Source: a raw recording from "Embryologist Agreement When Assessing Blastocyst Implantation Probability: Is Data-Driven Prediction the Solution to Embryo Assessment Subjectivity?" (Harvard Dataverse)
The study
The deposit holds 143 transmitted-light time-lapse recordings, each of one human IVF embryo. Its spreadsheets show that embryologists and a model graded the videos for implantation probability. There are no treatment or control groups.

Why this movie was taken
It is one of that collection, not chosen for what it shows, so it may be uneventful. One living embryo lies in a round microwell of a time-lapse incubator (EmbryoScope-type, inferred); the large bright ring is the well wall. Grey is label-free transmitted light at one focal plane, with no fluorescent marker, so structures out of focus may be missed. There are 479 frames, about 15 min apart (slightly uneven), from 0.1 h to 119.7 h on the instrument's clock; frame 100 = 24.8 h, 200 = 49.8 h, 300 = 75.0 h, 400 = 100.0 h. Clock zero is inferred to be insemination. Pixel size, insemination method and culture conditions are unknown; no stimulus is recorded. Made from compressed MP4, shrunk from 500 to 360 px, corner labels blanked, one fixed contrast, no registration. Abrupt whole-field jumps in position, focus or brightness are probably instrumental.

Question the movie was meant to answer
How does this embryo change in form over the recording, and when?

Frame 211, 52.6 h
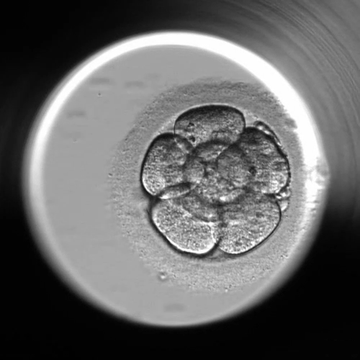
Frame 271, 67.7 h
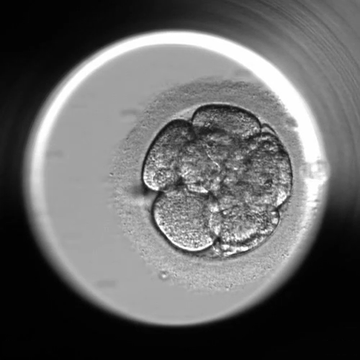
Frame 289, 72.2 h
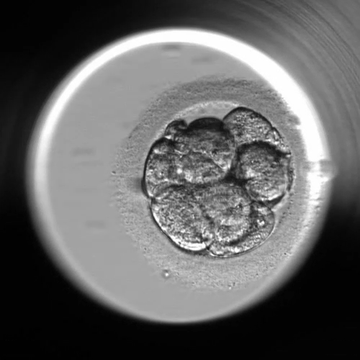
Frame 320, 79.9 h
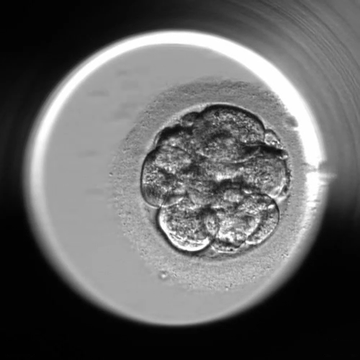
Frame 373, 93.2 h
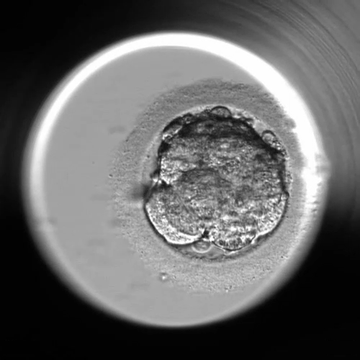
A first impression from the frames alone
Possible slow, fragmenting lineage: the last cell in the third round seems to give the last divider in the fourth. Seen: the lower right cell divides at about 55.4 h, over 4 h after its three neighbours, and sheds blebs. A smooth oval cell still sits against the same fragment crescent at 75.2–78.7 h and divides only at about 79.9 h, well after the other fourth-round changes at 67.9–72.2 h. If it is the same lineage, that cell cycle lasted roughly 24 h, against about 17–21 h for its neighbours. Inference: lateness may be inherited, through a mitotic error, a DNA-damage delay or cytoplasm lost to fragments. The rearrangement at 71.4–74.7 h interrupts tracking, so lineage identity rests mainly on position beside the crescent.

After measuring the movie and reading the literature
One late-dividing embryo cell, possibly its late daughter
In this one human embryo the last of four cells to divide shed fragments, and about a day later a cell in the same place was again a late divider; the cell itself could not be followed through two gaps, so they may or may not be mother and daughter, and either way the timing falls within published normal variation.

The test that the lineage claim needs, following the oval cell from birth to division, came out against it. Patch correlation of the oval body falls to 0.45 at frame 272 and 0.39 at 288, nearly as low as at real divisions, and frame 287 does not match the oval seen afterwards. Only the fragment crescent persists. Mother and daughter are therefore linked by place, not by tracking.

What is seen is simpler. The upper two-cell blastomere divides at frame 159 and the lower one a frame or two later, producing a left and a lower-right cell. Three of the four resulting cells divide again at about 49.6-51.4 h; the lower-right cell, 1 of 4, waits until frame 222, about 55.4 h, and blebs strongly. The bleb becomes a beaded crescent under the zona. This half is confirmed.

An oval cell beside the crescent splits at 320-321, about 80 h, after the 3 neighbours that could be timed (about 68, 70 and 72 h). Its rim can be traced in a kymograph from 229 to about 288 with a step at 271-274, then jumps and settles by 294 while another cell slides over it. Its outline is no smaller at 316, which favours an undivided cell, but motion at 271-278 and 288-296 is as high as at known divisions, so a hidden division or an exchange of cells is possible. A single focal plane could produce either the apparent continuity or the apparent break. One of the two daughters is lost early, and compaction hides later events. I put the same-clone reading at about 60%.

If true, the cycle was about 24.5 h, against about 17.5-21 h for those neighbours. That needs no special cause: a cell born over 4 h late divides late by addition. PMC5081708, the nearest paper opened, gives mean cycles of about 20-29 h for daughters of this blastomere and reports that it is usually last in the third round, and its daughter 2:2:2 last in the fourth in 34-42% of two cleavage types. PMC7571684 clusters late third-round with late fourth-round dividers. Mitotic error, DNA damage and lost cytoplasm are untested in these unlabelled images.

Of 3 other movies, 0 could be followed through both rounds, and one with a staggered third round leans against the pattern. The record does not discuss lineage, and the source paper could not be found.

Conclusion: one real late, fragmenting division; an unproven late daughter; a tendency already in print.

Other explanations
1. The oval after 294 is another blastomere that slid in (about 25%). For: breaks; the right cell's daughter covers the oval at 289-292. Against: that daughter would be only about 8 h old at 320, which seems short (inference).
2. LR's daughter divided in depth at 271-278 or 288-296 and 320 is another event (about 15%). For: motion and correlation as at known divisions. Against: no furrow seen, outline not smaller at 316 (by eye).
3. Inherited slowing from mitotic error, DNA damage or cytoplasm loss (about 5-10%, compatible with the main reading, untested). For: bleb at the same division. Against: no nuclear evidence, normal cycle length, n = 1.
4. Image origin. Single-plane projection could have produced the apparent continuity (one oval replacing another) or the apparent break (a cell passing over it), so it bears directly on the lineage claim. Instrument drift does not: at most 3 px, corrected, and the static patch stays at 0.79 or above. Every source frame is kept; no averaging or excerpting explains the two divisions.

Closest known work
Nearest: PMC5081708 (opened): 101 human time-lapse embryos, blastomere genealogies to the 16-cell stage. Same: unequal sister cycles; blastomere 2:2 is last in the third round in 84.2% of ME, 65.5% of EM and 69.2% of MM embryos; 2:2:2 is 15th in 42.1% of ME and 34.5% of EM; division times combine with those of preceding cells; mean 8-cell-stage cycles about 20-34 h. Differs: large sample; no focus, in the parts read, on a fragmenting last divider; it concludes that order becomes less fixed at 8 cells, which speaks against strong inheritance. Left as new here: only that the late third-round divider also shed fragments, in 1 embryo.
PMC7571684 (passages opened): 143 embryos; third- and fourth-round division order cluster together (mean order 1.69/2.23 versus 3.28/6.41), and late fourth-round dividers rarely join the inner cell mass. Differs: refractile-body markers, fate endpoint.
PMC11151110 (abstract only): the bigger 2-cell blastomere divides first.
PMC11092204, PMC8836137 (abstracts only): fragmentation and its proposed causes, including abnormal cytokinesis.

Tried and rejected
First registration with a fixed embryo mask locked onto the mask and missed drift; replaced by matching a static patch by the bead. First kymograph centre was too far out; repeated. Automatic crescent thickness was noisy and is not used. Motion energy cannot separate the oval from neighbours at 271-278 and 288-296. The dark-inclusion marker identifies the right cell, not the oval. Patch correlation was run as the identity test: it failed for oval body and right rim and passed only for the crescent. Even at quiet times the crescent's long-range match drops to about 0.5 within 3-5 frames (250 versus 251-261), so only its frame-to-frame values are used. An early reading that the lower 2-cell blastomere divided first was reversed on closer frames.

